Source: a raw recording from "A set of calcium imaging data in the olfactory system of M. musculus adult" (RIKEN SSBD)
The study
In vivo two-photon GCaMP imaging at several stages of the adult mouse olfactory system (sensory neuron cell bodies, their axon terminals in glomeruli, and mitral/tufted cell dendrites and cell bodies), comparing activity during nasal airflow and during odors at several dilutions.

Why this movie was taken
It is the naris-occluded recording; a companion recording has the naris open. The mouse is anesthetized. GCaMP3 reports calcium in mitral/tufted cell dendrites in olfactory bulb glomeruli. No odor is listed, and breathing times are unknown. Both panels show the same 453 x 40 µm strip. Top: gray fluorescence, lightly smoothed. Bottom: dF/F, black no change, red +12%, yellow +32%, white +60% or more, blue -10%, cyan -20%. The excerpt has 214 frames, 0.093 s apart, each the mean of two scans, covering 10.0 to 29.9 s of a 120 s recording. The dF/F baseline is the mean of the whole movie, so steady activity does not show as a change; a 4 µm blur hides fine detail, and the detector offset was not subtracted. Motion and bleaching are not corrected.

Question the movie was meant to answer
How does calcium in mitral/tufted dendrites behave over time and across the strip when the naris is occluded?

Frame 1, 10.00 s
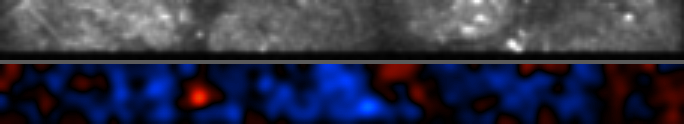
Mitral and tufted cells, the output neurons of the olfactory bulb, each send a primary dendrite into a glomerulus, where it branches into a tuft and receives glutamate from the axons of sensory neurons that share one odorant receptor. GCaMP3 in these tufts reports calcium entering with synaptic input and dendritic spikes. The strip appears to cross parts of about four glomeruli: rounded patches of labelled neuropil separated by dimmer gaps, with a few bright spots that may be thick dendrites or cell bodies.

In other work, airflow alone can drive sensory neurons, which are mechanosensitive as well as odor-sensitive, and so pace the bulb with breathing. Occluding the naris should remove most of that drive, leaving spontaneous sensory firing, intrinsic bursting, local circuits and centrifugal input. The test is what activity survives, and whether glomeruli share it.

At this moment the tufts are fairly quiet. Most neuropil sits near or slightly below its movie-long mean, lowest in the second glomerulus from the left, and no glomerulus is lit as a whole. The clearest rise lies on a small bright spot in the gap between the first two glomeruli; it may be a single active process, but slight tissue movement could produce it too. Low dF/F here does not mean silence, since steady firing is absorbed into the baseline.

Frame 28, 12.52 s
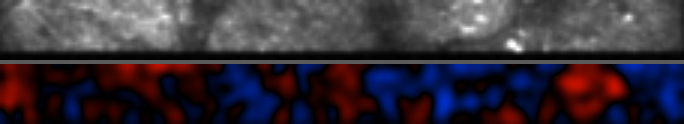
Separate glomeruli show modest calcium rises at different times, suggesting that their tufts are not driven by one shared input while the naris is occluded. The first glomerulus climbs above its mean by about 10.8 s, strongest along the edge facing the second, and is back below it by 11.2 s. The second follows at once: its tufts are raised from border to border at 10.9-11.1 s, by 6-8% on average and 15% locally, then fall below their mean by 11.3 s. The third rises briefly near 11.6-11.7 s. Part of the fourth, roughly 45 µm wide, is up from about 12.0 s and still up now.

Mitral and tufted cells of one glomerulus are known to be coupled by gap junctions and glutamate spillover, so spontaneous sensory input or an intrinsic burst could lift a tuft together; that is probably the source here. The second is the best case, because its rise fills one glomerulus and stops at its borders; the fourth's is more persistent but partial. Sideways tissue movement stays under half a micrometre, too little to produce rises this wide. The spot in the gap was gone by the next frame, too brief for GCaMP3 to report calcium clearing, so movement or noise is likelier than an active process.

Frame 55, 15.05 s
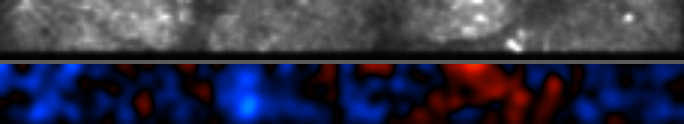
The tufts now show broad calcium rises that fill single glomeruli. The first is raised across its whole width at 12.6-12.8 s, by about 7% on average and 12-14% locally, with a weaker, mostly one-sided rise in the second, and both are below their means by 13.0 s. The second stays low until 13.4 s, climbs in patches by 13.7 s, and is raised by 5-7%, about 10% locally, across nearly its full width at 14.2 s. It falls back by 14.7 s and is below its mean by 14.8-15.05 s. Such rises probably reflect brief bursts shared by the mitral and tufted cells of one glomerulus, and a fall within half a second is plausible for GCaMP3 after firing stops. Their fit to glomerular borders, with bright landmarks steady, argues against sideways motion, though a small focus shift remains possible.

The fourth glomerulus loses its rise between 13.1 and 13.4 s. The third, patchy at first, is up at 14.7 s and still partly up now, after the second has faded. The order, first, then second, then third, with the fourth rising separately, repeats no earlier sequence, so separate drives to each glomerulus remain likelier than one common input.

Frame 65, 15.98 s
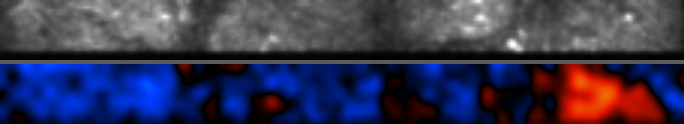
Part of the fourth glomerulus now produces the strongest calcium rise so far. Its tufts show only faint, patchy elevation at 15.5 s, jump to roughly 20-25% above their mean by 15.7 s, reach about 30% locally at 15.8 s, and are only slightly lower now. A rise within 0.2 s followed by a slower fall fits a brief burst of dendritic spikes or synaptic input, with GCaMP3 lagging as calcium clears. Nearby bright landmarks hold their positions, so sideways motion is unlikely.

The strongest response spans about 40 µm, with a weaker flank, and ends sharply toward the third glomerulus. What I called the fourth glomerulus may therefore hold two, or only some of its tufts may be active; the same uncertainty applies to its earlier partial rise.

The third has lost its rise, and the first and second are mostly below their means. Lateral inhibition could contribute, but the first was already low before this burst, so its timing does not show that. Strong, local activity clearly survives occlusion.

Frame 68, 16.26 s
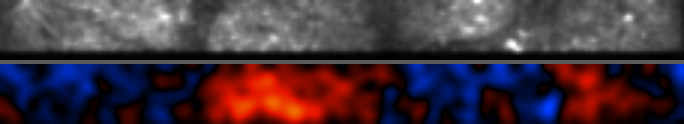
The second glomerulus now fires its strongest calcium rise yet, while the fourth recovers. Most of its tufts were below their mean at 15.98 s, reached it in patches at 16.07 s and were raised across nearly the whole glomerulus at 16.17 s. They now reach roughly 20% locally, mostly in the half facing the first glomerulus. Rapid recruitment within one glomerulus fits a shared burst, probably synchronized by common sensory input or by gap junctions and glutamate spillover; the uneven peak suggests unequal dendritic involvement. A bright process was already slightly raised beforehand, but that is too small to identify it as the initiator.

The fourth falls to about 10% locally, as expected when calcium clears after firing. The third, lying between them, stays mostly low, arguing against spread between neighbours. The tissue hardly shifts sideways, and a change of focus would not easily raise one glomerulus while lowering another.

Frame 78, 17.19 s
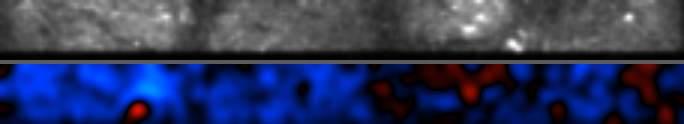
The second glomerulus ends its burst, and most tufts then enter a lull together. Its calcium falls from about 20% locally to below 10% by 16.45 s, lies near its mean at 16.54 s and mostly below it by 16.73 s. Clearance after firing stops is enough to explain this: measured from the floor the tufts reach between bursts, the signal halves in about 0.2 s, and GCaMP3 itself releases calcium with a half-time near 0.13 s at 37 °C [PMC4630588].

The first glomerulus rises across most of its width at 16.73 s, by about 6% on average and 10% locally, then drops by 16.91 s. The rise fills this glomerulus and not its neighbour, and the tissue barely moves sideways, so a weak, brief burst is likelier than movement. The third also rises briefly at 16.54-16.63 s, unevenly.

By 16.91-17.01 s nearly the whole strip is below its mean, and the first and second remain low now. This may be a common pause in spontaneous drive, but separate glomeruli could also fall quiet together by chance, and a shared focus change could mimic it. One small spot in the first is raised, perhaps a single process.

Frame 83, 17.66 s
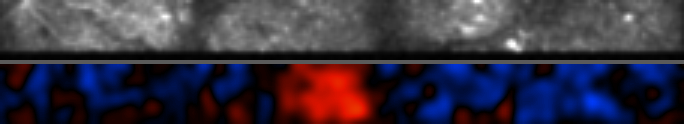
Part of the second glomerulus fires again, ending the shared lull, but this time in the half facing the third. Its tufts are below their mean at 17.38 s, rise faintly by 17.47 s, reach about 10% by 17.57 s and about 15% locally now. The rise begins in that half, spreads weakly toward the other at 17.57 s, then contracts to about 60-65 µm. Recruitment over 0.2-0.3 s fits a short burst, probably with glutamate spillover or gap junctions coupling nearby tufts. The 16.26 s burst peaked in the opposite half, so this patch may contain separately driven dendrites, or even two glomeruli.

The first glomerulus sinks to its lowest at 17.29-17.38 s near the second, then returns almost to its mean. Returning spontaneous input or a focus shift could explain this; its fall precedes the second's rise, so inhibition from this burst cannot have started it. The raised spot noted at 17.19 s vanished within 0.1 s, too fast for GCaMP3 decay, so movement or noise is likelier than an active process.

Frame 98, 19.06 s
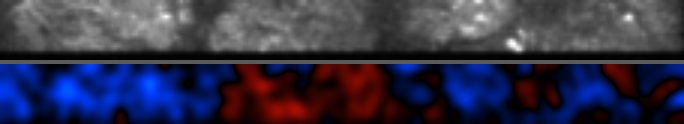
Activity in the mitral and tufted tufts again shifts between glomeruli. The second glomerulus's burst falls from about 15% locally to only a few percent by 17.85 s, and the whole patch sits below its mean by 18.1-18.4 s. Its calcium clears at the same pace as after the 16.26 s burst, so firing probably just stopped.

The fourth is raised by up to about 10% across most of its width at 17.85 s, holds at 18.13 s and is fading by 18.41 s. It then produces a more local rise, about 15% at 18.78 s, gone by 19.06 s. This second rise ends sharply toward the third glomerulus, as at 15.98 s, so probably the same subset of dendrites, or a separate glomerulus, was re-engaged. The third rises only weakly around 18.3 s, and the part of the first facing the second briefly near 18.7 s.

The second now shows a modest rise over most of its width while the first is low. Lateral inhibition is possible, but the first was already falling before the second rose and keeps a similar depth of dip seen at other times, so loss of its own drive is at least as likely; a focus shift cannot be excluded.

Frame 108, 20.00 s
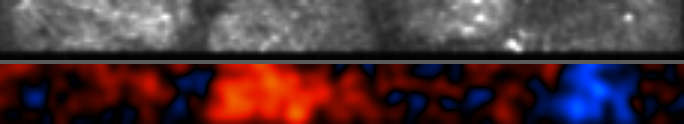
The tufts leave a brief lull, and then two neighbouring glomeruli fire in turn. Nearly the whole strip is near or below its mean at 19.25 s. The first glomerulus recovers faintly by 19.53 s, and calcium then builds in the part facing the second, reaching about 15% over roughly 60 µm at 19.81 s. By now it has fallen to a few percent, about as fast as GCaMP3 can report, so movement may have sharpened the drop.

The second glomerulus, still near its mean at 19.81 s, begins to rise at 19.90 s and now reaches roughly 20% in the half facing the first, with a weaker rise beyond. This resembles the 16.26 s burst, suggesting that the same dendrites were recruited again. At 19.90 s the gap is raised too, by about 8%, joining the active edge of the first to that of the second, and it is quiet again now. This is the best case so far for excitation passing between neighbours, perhaps through processes crossing the gap, but a single frame cannot separate spread from two bursts that overlap or from slight movement.

Part of the fourth has sunk about 5-10% below its mean since 19.81 s while a bright spot beside it holds steady. Its tufts have probably lost tonic drive or been inhibited, but the dip precedes the second's burst, which therefore did not start it.

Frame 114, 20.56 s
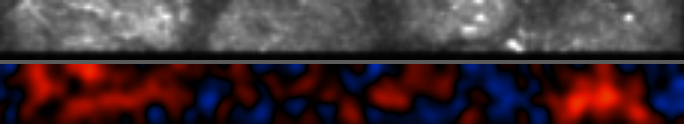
The second glomerulus recruits the rest of its tufts and reaches its strongest calcium rise so far. The half facing the first leads; by 20.09 s the whole width is raised, locally to nearly 30%. Calcium then declines smoothly, to about 10-15% at 20.28 s and near its mean now, as GCaMP3 should report clearance after a real burst. The halves join within 0.1 s, up to one shared border, so a common drive or tight coupling now reaches the whole patch; this does not settle whether it is one glomerulus with unequally driven dendrites or two that abut.

Part of the third rises from 20.18 s, peaks near 20% locally at 20.28-20.37 s, and has mostly faded. Its opposite margin rises less, so only some of its dendrites join. The fourth leaves its dip by 20.18 s, and the same tufts now reach about 15%, perhaps through returning drive or rebound from inhibition.

This neighbour-to-neighbour order resembles spread, but the first rises again alongside the fourth, and earlier bursts skipped neighbours, so coincidence remains possible.

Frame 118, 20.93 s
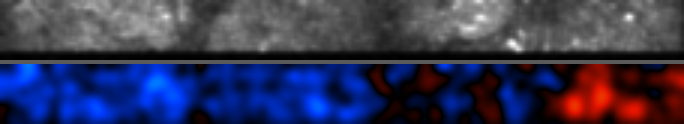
The fourth glomerulus builds its rise into a full burst while the first and second fall quiet. Its tufts hold near 15% until 20.65 s, reach about 25-30% locally at 20.74 s, stay close to that at 20.84 s and are back near 15% now. The strongest part spans about 40 µm with a weaker flank, ending sharply toward the third glomerulus as at 15.98 s, so the same dendrites were probably re-engaged. The bright landmarks beside them hold still, favouring real calcium entry.

The first glomerulus loses its rise by 20.65 s, and both it and the second sink roughly 10% below their means by 20.84 s. In the second this may be a pause after its burst, with tonic firing briefly stopped. Long-range inhibition from the fourth is possible, but the nearer third stays near its mean, so a shared loss of drive is at least as likely. The first's oblique process fades after 20.74 s, so a focus shift may deepen its late fall.

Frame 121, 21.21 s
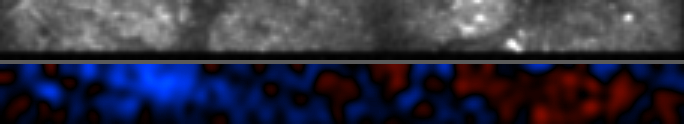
The fourth glomerulus clears calcium after its burst while the second leaves its pause. In the fourth, the tufts fall from about 15% locally to about 10% at 21.02 s and only about 5% now, a steady decline with no renewed rise. That pace, with the adjacent landmarks steady, fits GCaMP3 reporting calcium extrusion and buffering once firing stops.

The second returns from about 10% below its mean to near it over 0.3 s, patchily and without a burst, so tonic synaptic drive has probably resumed. This recovery begins while the fourth is still raised, which neither requires nor excludes long-range inhibition.

The first lags: the part facing the second sinks to about 10% below its mean on average, locally 15-20%, at 21.02-21.12 s and remains low, while the rest recovers. A bright spot there dims with it, as expected if that spot belongs to the same tuft, and the tissue does not shift, so these dendrites have probably lost more of their drive; a focus shift could still deepen the dip. The third shows only a weak rise, too small to call a burst.

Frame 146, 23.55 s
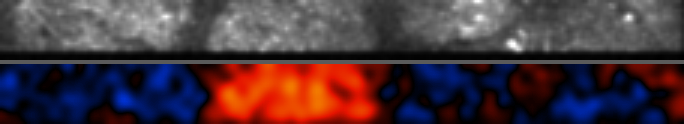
The second glomerulus fires two whole-tuft bursts about 1.3-1.4 s apart, the later one among its most uniform. A smaller rise comes first, up to about 10% at 21.30-21.40 s and mainly in the half facing the third. Its tufts then share a dip with the first at 21.96 s, rise by roughly 10-15% across their width at 22.24-22.33 s, and are below their mean by 22.80 s. Still low at 23.17 s, they now reach about 20% from border to border. Such even recruitment probably reflects strong shared input or tight coupling by gap junctions and spillover, whether this patch is one glomerulus or two that abut. Both neighbours stay mostly low and the first's oblique process is little changed from 23.17 s, favouring real calcium entry over movement.

The fourth produces a local rise at 21.49-21.58 s, the third rises with the second at 22.33 s, and the first is raised, away from the second, at 21.58 and 22.7-22.8 s. Bursts therefore sometimes coincide, without a fixed order. A small spot in the gap between the first and second lights up at 23.17 s for a single frame, too briefly for GCaMP3, so movement or noise is likelier than an active process.

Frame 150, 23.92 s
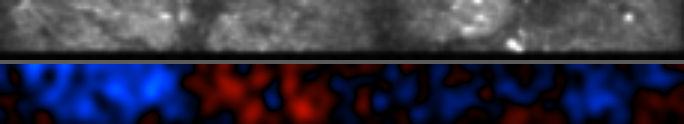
The second glomerulus sustains its burst briefly, then clears calcium unevenly. Its tufts stay near 20% from border to border through 23.64 s. By 23.73 s the half facing the third has dropped to about 10%, while the half facing the first remains near 15-20%. Both are lower at 23.83 s, and only patches a few percent above the mean remain now. Probably the dendrites nearer the third stopped firing first or were less strongly driven, again suggesting unequal drive across this patch.

These tufts fall about 5% below their mean between bursts, so calcium decays toward a floor lower than zero dF/F. Measured from that floor, the signal halves in about 0.2 s after this burst, a pace GCaMP3 can follow.

The first glomerulus deepens its dip from 23.73 s to about 6% below its mean on average, 10% locally. Delayed lateral inhibition is possible, but it was already as low at 23.3-23.5 s, before this burst peaked, so lost drive could also explain this. The third stays near its mean, and part of the fourth stays low.

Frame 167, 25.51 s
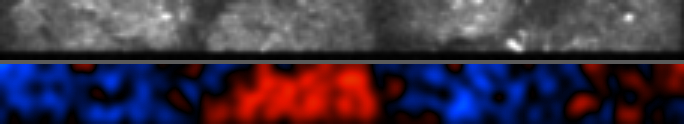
The first glomerulus fires its strongest whole-tuft burst so far, and its neighbour, the second, takes over as it falls silent. After a mostly low spell in both at 24.20-24.76 s, broken by a faint rise in the first at 24.29 s, calcium in the first climbs from slightly below its mean to roughly 10% above, up to 20% locally, by 24.95-25.04 s, nearly from border to border. It remains raised at 25.23 s and is below its mean now. Fast, whole-width recruitment fits a shared burst. The decay, halving in 0.2-0.3 s toward the floor between bursts, suits GCaMP3, and the glomerulus's oblique process is visible in its dips and rises alike, so calcium rather than focus probably sets the sign of the signal.

The second sinks about 5%, locally 10%, below its mean while the first is active, then reaches about 10%, locally 12-14%, strongest toward the third. Reciprocal lateral inhibition followed by release is possible, but the second was already low beforehand, and the two have shared lulls, so independent drives could also alternate by chance. The third and fourth show only weak, patchy changes.

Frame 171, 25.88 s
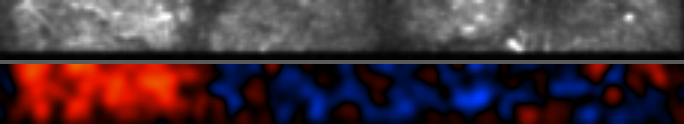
The first glomerulus fires again as the second clears its calcium, extending their alternation to first, second, first. The second holds roughly 10-15% locally through 25.60 s, now raised up to the border facing the first, falls to about 5% by 25.70 s, and is near or slightly below its mean from 25.79 s.

The first stays below its mean until 25.60 s and reaches it by 25.70 s. Its tufts facing the second then lead, at about 7% on average and twice that locally by 25.79 s, and now almost the whole width is raised, by about 10% and locally 15-17%, as strong as its burst at 25.04 s. Recruitment over 0.1-0.2 s suggests a shared burst, spread by glutamate spillover or gap junctions. The oblique process sharpens by 25.70 s but changes little during the main rise, favouring real calcium entry.

The first recovers as the second declines, as expected for release from lateral inhibition, though independent drives could also alternate. The third dips 5-10% at 25.70-25.79 s and partly recovers; the fourth stays patchy.

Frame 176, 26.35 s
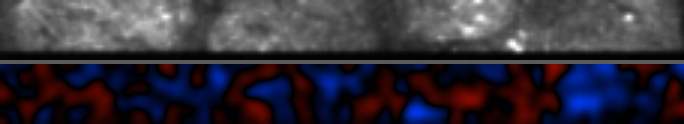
The first glomerulus ends its burst, but this time the second does not take over. Calcium in the first stays at roughly 15-20% through 26.07 s, lasting longest in the part facing the second, drops to about 5-8% by 26.16 s and lies near its mean from 26.26 s. The oblique process remains visible through most of that fall, so calcium clearance after firing stops is likelier than movement alone.

The second only drifts from slightly below its mean toward it, in patches. Release from inhibition by the first is therefore not enough to trigger it, which weakens the reciprocal-inhibition reading and favours separate drives.

The fourth splits: tufts nearer the third sink to about 10% below their mean from 26.16 s and stay there, while its far margin is raised about 10-15% at 25.98-26.16 s, then fades. The bright spot between them holds still. Probably these dendrites have different inputs, perhaps belonging to two glomeruli, with the sunken group losing tonic drive. The third shows no clear burst.

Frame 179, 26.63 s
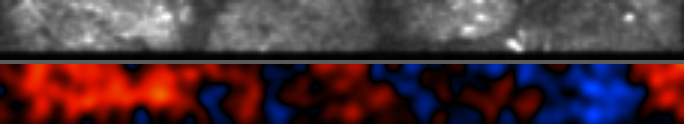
The first glomerulus fires again without the second firing in between, which breaks their alternation. Its calcium lies near the mean at 26.35 s, rises faintly in the half away from the second by 26.44 s, is raised by roughly 12-15% across nearly its full width at 26.54 s, and now reaches about 20% locally near the second. At 25.88 s the tufts facing the second led, so no fixed set of dendrites starts these bursts; shared sensory input or coupling probably recruits the rest. The oblique process stays visible as the rise develops, favouring real calcium entry.

Successive rises in the first began roughly 0.75-0.85 s apart. That could reflect intrinsic bursting or residual breathing-related drive, but three events with unknown breath times cannot establish a rhythm.

The second shows only weak patches. The fourth splits again: tufts nearer the third stay about 10% below their mean while its far margin climbs to about 15%, with the bright spot between steady, supporting separate inputs.

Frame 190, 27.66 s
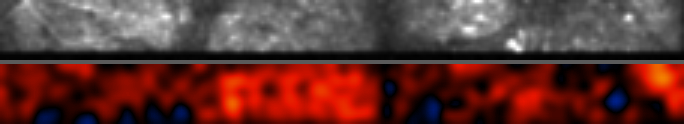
The first glomerulus builds its burst to its strongest level so far, fires again, and the second then takes over. Calcium in the first's tufts peaks at 26.91 s, about 17% above the mean on average and nearly 30% locally, falls to roughly 8-12% locally by 27.19 s, and is back at 20-25% across most of its width at 27.47 s. It is now only a few percent above its mean; halving in about 0.2 s is within GCaMP3's reach once firing stops.

This fourth successive rise starts about 0.8-0.9 s after the third, so a slow rhythm is more credible than before, although the two peaks are only 0.55 s apart. Intrinsic bursting or a central rhythm under anesthesia could set it. The faint sideways movement of the tissue, probably breathing, repeats about 2.65 times a second and carries almost nothing at this slower pace, so breathing-locked movement is unlikely.

The second fires only in the part facing the third at 26.82 s, while the first is active. It stays near its mean until 27.47 s, then reaches about 10%, locally 12-15%, from border to border now. Firing alongside and after the first argues against strict reciprocal inhibition.

The third rises modestly at 27.0-27.3 s. In the fourth, the sunken tufts recover after 27.28 s, while the far margin, weak meanwhile, reaches about 20% locally.

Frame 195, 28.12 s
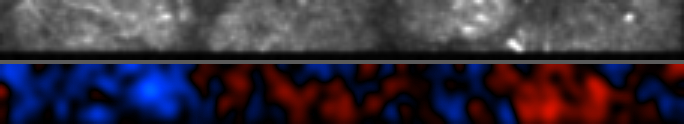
The second glomerulus completes a brief whole-tuft burst and clears its calcium, while the first sinks into a pause. In the second, calcium jumps from 12-15% to about 20-25% from border to border at 27.75 s, eases through roughly 15% at 27.94 s, and lies near its mean now. Nearly uniform recruitment, sharply confined to this neuropil, again suggests shared input or tight coupling, and the smooth decline fits GCaMP3 reporting clearance.

The first hovers near its mean until 27.94 s, then falls to about 10-15% below, deepest facing the second. Its dip follows the second's peak, so delayed lateral inhibition is possible, but loss of tonic drive is equally plausible. The oblique process remains visible, making a focus shift less convincing. By the suggested 0.8-0.9 s rhythm its next rise is due about now; none has begun.

In the fourth, the far margin's rise fades by 27.84 s, while the formerly sunken tufts now reach about 10%, again indicating separate inputs.

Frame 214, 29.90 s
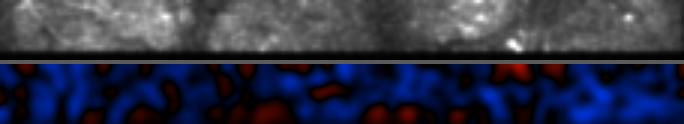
The tufts fall into a mostly quiet state, with only weak calcium rises and no strong burst. The first glomerulus leaves its dip late: it is below its mean until 28.41 s, then rises across most of its width at 28.50-28.59 s, by about 5% and locally 10%, fades by 28.7 s, and rises as weakly again at 29.62-29.71 s. The rise expected near 28.1 s therefore came about 0.4 s late and much smaller, so the suggested 0.8-0.9 s rhythm is at best intermittent.

The second mostly sits about 4-5% below its mean from 28.9 s, locally 10% at 29.34 s, then rises only in a patch near the first. The third's rises at 28.41-28.69 s and 29.34 s centre on bright processes whose sharpness varies, so movement may contribute. The fourth loses its rise by 28.41 s and drifts lower.

Now nearly all the tufts are slightly low. A shared reduction in spontaneous or central drive could do this, but such spells are no commoner in this excerpt than expected if the glomeruli fell quiet independently, so coincidence is enough. Over this excerpt, occlusion left irregular bursts, often confined to one glomerulus or part of one. The tufts show no clear calcium rhythm at the pace of the tissue's probable breathing movement. How much airflow normally adds requires the open-naris recording.

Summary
Mitral and tufted cells branch into glomerular tufts, where sensory axons excite them and local circuits couple and inhibit them; GCaMP3 reports the resulting calcium. With the naris occluded, these tufts alternated between lulls and brief bursts, usually lasting under a second; the strong ones peaked 15-30% locally above their movie-long mean. The second glomerulus burst throughout, from 11.0 s: one half led at 16.26 s, the other at 17.66 s, and the whole tuft fired at 20.09, 23.55 and 27.75 s. Part of the fourth burst at 15.7-16.0 s and again, in apparently the same dendrites, at 20.7-20.8 s. The first rose weakly, sometimes across its whole width (12.7 s), until about 24.9 s, then fired repeatedly until 27.5 s. The third rose only weakly or in part. After each burst in the first and second, calcium usually halved toward its floor in about 0.2-0.35 s, a pace GCaMP3 can follow. Probably spontaneous sensory, intrinsic or centrifugal drive starts bursts, and gap junctions and glutamate spillover recruit neighbouring dendrites within one glomerulus.

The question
Largely answered for this pair of recordings. During occlusion dendritic calcium remains active but irregular and local: bursts fill one glomerulus or part of it, without a fixed order or a consistent wave along the strip. At 20.93 s the fourth is active while the first and second are low; at 25.88 s the first is active almost alone. The open-naris companion shows what appears to be the same strip. There the tufts also burst irregularly, with slow rises of similar size in the first and second and larger ones in the third and fourth, but a rhythm near 2.8 per second is added, up to 29% of the variance in one half of the second and 15% in the fourth. The tissue sways sideways at nearly the same pace in both recordings (2.65 and 2.8 per second, under half a micrometre), probably with breathing. Calcium follows that movement closely only with the naris open (coherence 0.5-0.9, against 0.3 or less when occluded). The movement is no larger with the naris open, so it does not explain the rhythm. Airflow therefore probably supplies the breathing-locked drive, and occlusion removes it while sparing slower bursts. The movie-mean baseline hides steady activity, breathing was not recorded, changes of focus are uncorrected, and each condition is one 20 s excerpt.

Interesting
1. Dendrites within one apparent glomerulus act separately. The fourth's far margin is almost unrelated to the rest (correlation 0.04), so it is probably a different glomerulus. The second's halves rise together here (0.87) but part sharply with the naris open (0.59), where one half carries most of the breathing-pace rhythm; it could be one unequally driven glomerulus or two. Mapping glomerular borders with labelled sensory axons and imaging deeper volumes would test it.

2. The first glomerulus started four rises roughly 0.75-0.9 s apart, from 24.9 to 27.5 s, then rose late and weakly at 28.5 s; the same spacing is absent before 24 s. Intrinsic bursting or a central rhythm could explain it. Breathing-locked movement is unlikely, because the tissue moves about 2.65 times a second. Confidence in a rhythm is low. Longer recordings with respiration, then blocking glutamate receptors locally, would help.

3. Lulls sometimes span the strip (17.0, 19.25 and 29.90 s), but no more often than expected if the glomeruli fell quiet independently, so a shared loss of drive is not needed. In other work, blocking the olfactory nerve left spontaneous mitral and tufted firing largely intact in rats [PMC3166066], and plugging a nostril lowered but did not silence basal glomerular activity in awake mice [PMC13116878], so the surviving bursts need not come from the nose. Silencing sensory axons or centrifugal fibres during occlusion would tell which source drives them.

